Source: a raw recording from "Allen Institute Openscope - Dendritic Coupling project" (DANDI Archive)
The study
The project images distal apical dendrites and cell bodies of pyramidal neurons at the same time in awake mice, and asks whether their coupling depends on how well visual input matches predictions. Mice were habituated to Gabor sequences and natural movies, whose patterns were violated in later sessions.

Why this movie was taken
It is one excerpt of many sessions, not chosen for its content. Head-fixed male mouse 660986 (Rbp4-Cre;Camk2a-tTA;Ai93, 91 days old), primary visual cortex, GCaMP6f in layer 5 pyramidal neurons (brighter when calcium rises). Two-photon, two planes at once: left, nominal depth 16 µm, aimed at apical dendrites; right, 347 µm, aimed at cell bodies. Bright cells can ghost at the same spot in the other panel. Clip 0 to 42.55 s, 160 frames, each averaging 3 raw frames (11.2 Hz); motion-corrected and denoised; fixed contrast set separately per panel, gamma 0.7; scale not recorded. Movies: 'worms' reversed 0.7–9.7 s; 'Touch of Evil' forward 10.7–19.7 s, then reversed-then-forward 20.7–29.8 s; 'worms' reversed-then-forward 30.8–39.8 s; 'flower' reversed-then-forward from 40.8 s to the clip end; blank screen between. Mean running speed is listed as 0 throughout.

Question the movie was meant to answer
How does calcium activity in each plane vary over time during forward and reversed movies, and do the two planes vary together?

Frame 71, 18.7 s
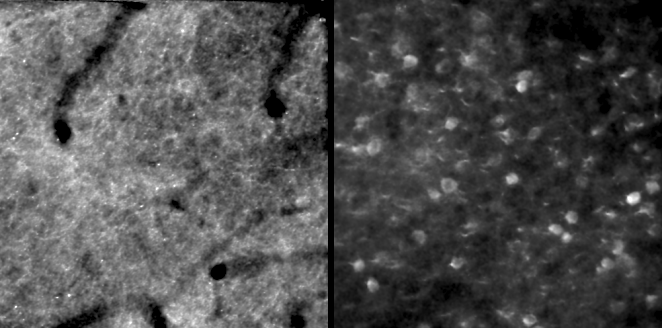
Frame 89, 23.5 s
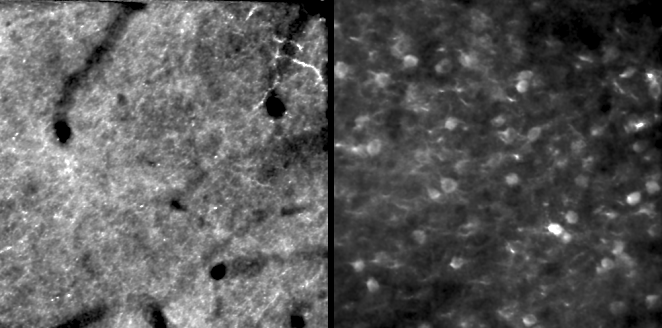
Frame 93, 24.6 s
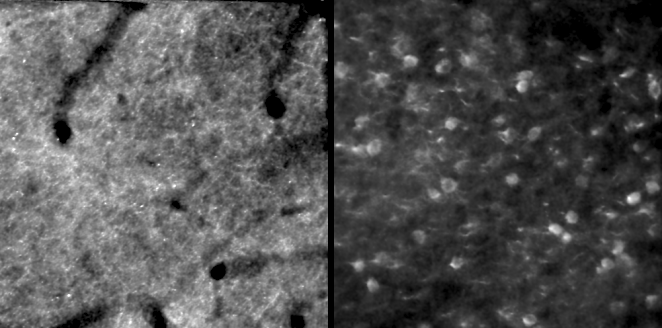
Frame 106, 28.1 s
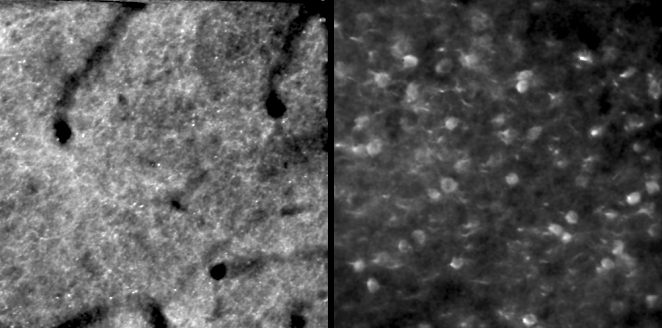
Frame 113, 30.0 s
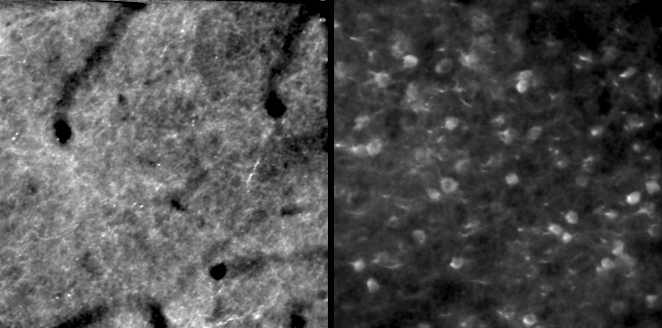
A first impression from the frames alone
Repeated tuft-soma combination with a disproportionately variable tuft signal. Seen: the same soma and the same superficial pieces rise together at 15.3-15.8 s and 31.0-31.6 s. The notes put the second dendritic signal at about a third of the first. The soma is intense both times, and other active cells differ between events. Established: in V1 layer 5, tuft transients nearly always accompany somatic ones, and weaker somatic events fade on the way up (PMC6974354). Inference: this is probably one neuron whose spread to the tuft is graded or nonlinear. The strong event came during forward play and the weak one just after a reversed onset, but two events cannot tie amplitude to direction.

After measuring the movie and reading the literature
Same neuron, uneven signals in body and branches
In 8 of 8 events measured in two recordings of one mouse, a deep nerve cell lit up together with the same fine branches near the brain surface, so they are very probably one cell, but how bright the branches became relative to the cell body differed between events for reasons not tested.

Three decisive tests could not be run: no z-stack to trace the trunk, no un-denoised or unclipped data, and only short excerpts of each session. Conclusions are limited to one neuron in one mouse.

The reader saw a deep layer 5 cell body and kinked superficial branches brighten together twice, the second branch signal being about a third of the first. Both events are in the pixels, far above noise, and no other deep cell was strongly active in both. Twelve days earlier, during Gabor sequences, the same cell body rose with parts of the same branches in 6 of 6 events, while no other deep cell took part in more than three. With 8 of 8 paired events, one neuron is very probable, though still inferred. The reader's refuting case, the branches active alone, appears at frames 128-129 only in averages: another neuron's process crosses there.

The claim of a disproportionately variable tuft was exaggerated by clipping. Unclipped pixels show that the soma itself fell to about half (0.44-0.52), against 0.30 for the tuft; soma rings agree. The tuft thus dropped about 1.5 to 1.7 times more than the soma, rather than three times. In this movie the basal dendrites beside the soma fell as much as the tuft (0.24-0.36), which by itself suggests a general dendrite-soma difference rather than a tuft mechanism.

The Gabor session cuts against that simple reading. Across five clear events the tuft step stayed between 169 and 239 units while the soma ranged from 195 to 681; basal steps went with the soma (r = 0.77) but the tuft did not go with basal (r = -0.17). At frame 110 the tuft was full-sized while soma and basal signals were weakest. That supports variable tuft-soma coupling, but it rests largely on one event riding on a decaying baseline; without it the ratio varies only 1.6-fold. The two sessions also deviate in opposite senses, so no transfer curve is established.

Averaging three frames, denoising, GCaMP6f nonlinearity, clipping or a slight focal change could have produced part or all of the unequal amplitudes. They are unlikely to have produced the pairing. Movie direction is untestable with two events. In a third session the soma fired strongly with no tuft rise in 0 of 3 events, but tuft patterns from the main movie barely recur there, so the plane probably differs, although its static texture matches fairly well.

The record reports no such result and no paper on the dataset was found. PMC6974354 already reports strong but asymmetric V1 layer 5 coupling and scatter in paired amplitudes. What is left is one pair followed across two sessions: a new case of a known kind.

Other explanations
1. General dendrite-versus-soma difference (weaker burst; all dendrites fall more than the soma), about 25%. For: main-movie basal ratio 0.24-0.36 equals the tuft ratio. Against: in the Gabor session tuft and basal steps do not go together (r = -0.17, 1 of 5 events grossly discordant).
2. Processing, indicator or optics (denoiser suppressing weak brief signals, GCaMP6f nonlinearity or saturation, small Z change, overlapping events), about 25% as the main cause of the unequal amplitudes. For: fragmentary event-2 tuft; baseline correlation 0.92 against 0.97; Gabor steps ride on decaying baselines; tuft steps nearly flat. Against: drift is flat; no test could exclude the denoiser.
3. Display clipping alone, under 10%. For: it causes much of the apparent soma equality. Against: unclipped pixels and all soma rings give about 0.5.
4. Two different cells by coincidence, under 5%. Against: 8 of 8 paired events.
5. Movie direction: cannot be judged from two events; amplitude also varies under plain Gabor sequences.

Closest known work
PMC6974354 (opened, passages) is nearest: V1 layer 5 soma, trunk and tuft imaged semi-simultaneously in awake mice. Same: tuft events almost always accompany somatic ones, small somatic events attenuate with distance, tuft branches co-activate, and its Figure 5C caption describes a scatter of event amplitudes in two compartments with residuals from a linear fit. Differs: mostly GCaMP6s, traced neurons, plane pairs 170 um apart, no reversed movies; the passages read give no basal-dendrite comparison. Left as new: only one soma-tuft pair followed across two sessions 12 days apart, with basal dendrites beside it.
PMC10860604 (opened, passages): same programme; somata and dendrites not from the same neurons.
PMC10192216 (opened, passages): same mouse line, separate planes.
PMC7001879 and PMC11677229 (abstracts only): tuft-wide events in barrel cortex.

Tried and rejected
First conclusion, that the tuft merely falls along with all dendrites: narrowed after measuring the Gabor session, where tuft and basal steps disagree.
Nodes picked from event 2 gave a steep gradient (0.47 to 0.13); replaced by nodes from another session (0.38 to 0.22).
Annulus-subtracted basal ratio (0.15): rejected because the annulus includes the cell's own processes.
A wide tuft mask from Gabor frame 76: rejected, because its V-shaped branches are absent at larger soma events and may belong to another cell active only then.
Soma firing without tuft in rec_15985168: not claimed as decoupling; tuft patterns barely recur there (best match 0.28 against shifted-null maximum 0.23; 0.42 against 0.25 in the Gabor session). However, fine static texture matches the main movie better there (0.455) than in the Gabor session (0.172), which counts against a simple plane mismatch.
Beaded processes following the soma there (bead2 r = 0.82) were not identified.
The ghost was tried as an unclipped soma measure: noisy in the Gabor session, higher than the soma ratio in the main movie peak (0.64).

